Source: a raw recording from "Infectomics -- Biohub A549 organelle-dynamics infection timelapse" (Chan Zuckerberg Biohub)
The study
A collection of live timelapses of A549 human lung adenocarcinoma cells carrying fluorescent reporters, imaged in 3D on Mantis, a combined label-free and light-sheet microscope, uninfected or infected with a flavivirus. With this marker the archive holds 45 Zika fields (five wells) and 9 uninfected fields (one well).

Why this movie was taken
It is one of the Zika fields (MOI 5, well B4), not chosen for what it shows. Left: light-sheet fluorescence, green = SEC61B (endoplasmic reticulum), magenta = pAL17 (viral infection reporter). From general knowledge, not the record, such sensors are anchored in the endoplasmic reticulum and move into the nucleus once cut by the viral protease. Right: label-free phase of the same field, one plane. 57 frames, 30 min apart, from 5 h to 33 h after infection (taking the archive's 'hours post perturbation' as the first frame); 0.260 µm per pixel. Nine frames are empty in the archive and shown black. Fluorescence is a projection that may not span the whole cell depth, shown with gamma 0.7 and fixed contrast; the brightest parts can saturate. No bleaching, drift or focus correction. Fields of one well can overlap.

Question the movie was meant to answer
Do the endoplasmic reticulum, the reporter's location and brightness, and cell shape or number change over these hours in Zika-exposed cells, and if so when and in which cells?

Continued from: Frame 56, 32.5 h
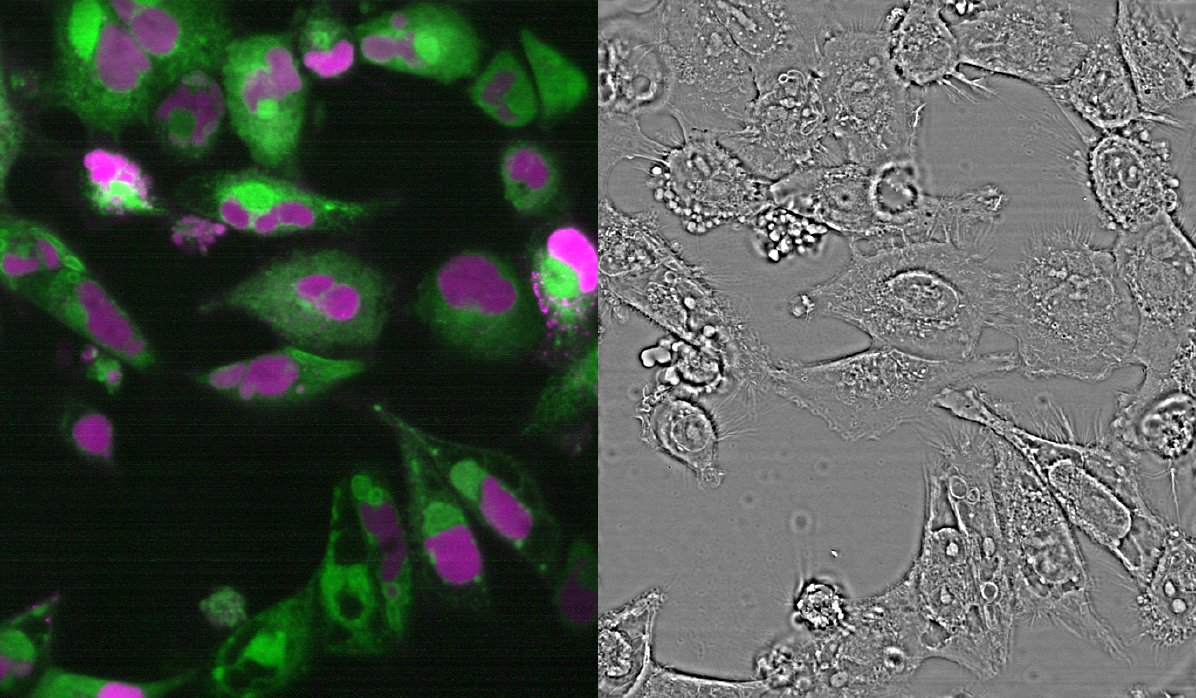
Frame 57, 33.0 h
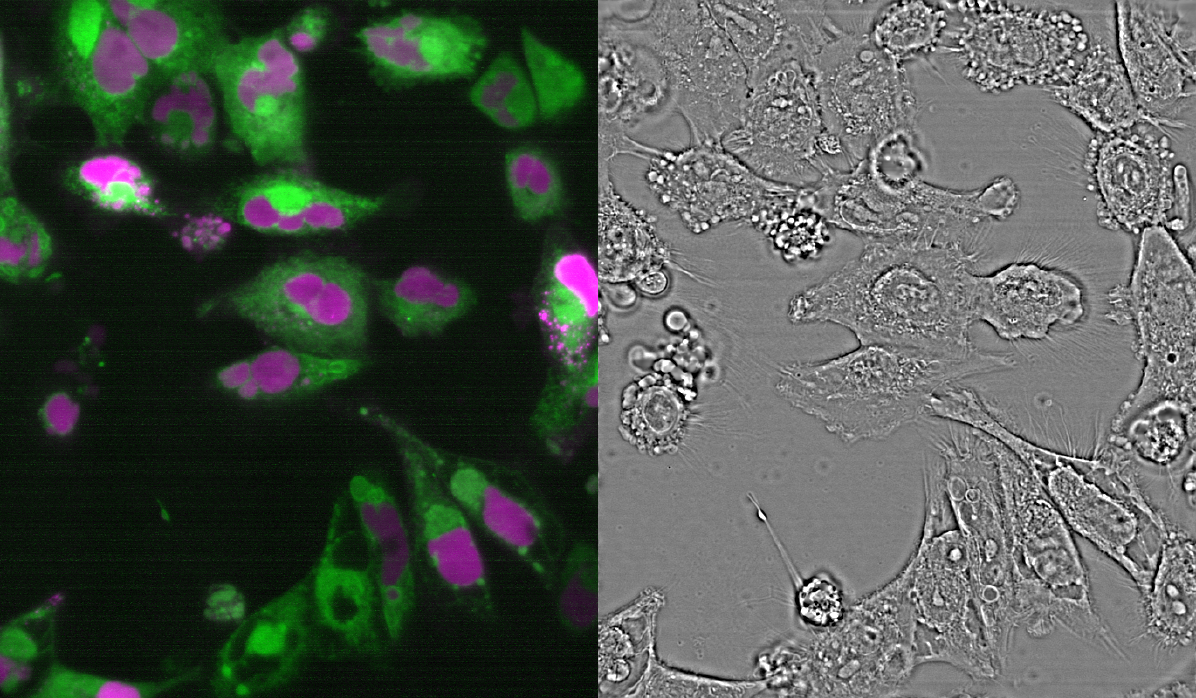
Contraction now spreads through cells that have already released pAL17. The right slow responder pulls in its broad edge within half an hour, leaving long retraction fibres. Its nucleus shrinks and regains a small separate lobe but keeps its reporter, so mitotic envelope breakdown is unlikely. Loss of adhesion or rising actomyosin tension probably explains this; stress or early death is possible, but it has not fragmented. Because lobing returns as the cell contracts, nuclear bending seems partly mechanical and is a poor marker of viral remodelling alone. Its left partner stays spread and bilobed.

Near the upper edge, a cell with a large ER body becomes ringed with blebs as its SEC61B-marked margin turns granular, while the long cell at the left withdraws toward the edge of view. The SEC61B-rich cell that fragmented at 32.5 h is now vesicles with little ER signal, confirming death.

By 33 h, pAL17 release has clearly preceded this late contraction in one traced cell, which fits infection but does not prove Zika caused it.

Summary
Zika replicates on the ER, so SEC61B reports on the infected organelle. pAL17 probably sits there until viral protease frees a fragment for nuclear import. At 5 h the ER is mostly reticular and nuclei hold moderate pAL17, no more relative to cytoplasm than in uninfected fields, so that early signal is baseline leakage. Interphase nuclei begin to brighten at about 8 to 9.5 h. The typical nuclear-to-cytoplasmic ratio climbs from 0.7 at 5 h to 1.2 at 13 h and about 1.9 at 15 h, while uninfected cells stay near 0.6 to 0.7 to the end. Divisions are frequent until about 15 h, dispersing nuclear pAL17 and re-importing it as envelopes re-form. ER beads and compact or ring-shaped bodies appear from about 10 to 15 h and are common by 18.5 h, often beside indented or lobed nuclei. A late set of cells releases reporter only between about 19.5 and 29.5 h. One early releaser dies at 23 h, and from 30 h several more cells contract, bleb or fragment. By 33 h the once nearly continuous layer has wide gaps, though many cells remain attached.

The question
Largely answered, with causation inferred. Reporter shifts toward nuclei in most reporter-positive cells from about 8 h, and a second Zika well shows the same; uninfected fields do not. Reporter in the cytoplasm and puncta also fades in uninfected cells, so puncta loss and dimming alone are not viral; the nuclear gain is, and cytoplasmic reporter falls further relative to SEC61B with Zika. Dense ER patches cover 3 to 4% of cell area through most of the movie, against under 1% in uninfected fields, and occur also in reporter-poor cells, whose infection is unreadable. Shrinkage and death are clearest from 30.5 to 33 h. Cell-covered area falls from about 78% to 45%, whereas in uninfected fields it grows from 34 to 40% to over 60%. Net cell number is uncertain because cells divide, die and cross the field edge. The control fields come from one well and overlap, and nothing here stains virus, so Zika's role is well supported but not proven cell by cell.

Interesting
1. Nuclear pAL17 depends on division history as well as cleavage. Reporter-rich nuclei refill within an hour of mitosis, whereas the daughters born near 15 h keep dim nuclei for five hours. The former probably re-import an already soluble fragment, the latter hold uncut reporter. I am fairly confident; a protease-dead reporter and a chromatin marker would test it.

2. The late responders are sister pairs. Sisters born near 15 h rise together from 20.5 h, a weakly reporting pair born at 13.5 h from about 19.5 h, and the pair born at 7.5 h crosses over at about 23 and 26 h. A shared inherited infection, a shared slow state, or a second round of virus reaching neighbours could each do this; I cannot choose. Blocking spread with neutralising antibody after entry, then staining for viral protein in tracked sisters, would separate these.

3. Nuclei lobe around ER bodies, but not in a fixed order: in two sisters bending follows release, in another cell folding precedes it, and one nucleus rounds up and re-lobes as its cell contracts. In A549 cells Zika gathers replication membranes at the microtubule-organizing centre (PMC13288479), so viral remodelling probably combines with contractile force. I am moderately sure of a mechanical part. Staining for double-stranded RNA and the centrosome, plus nocodazole or myosin inhibition in infected and uninfected cells, would test this.

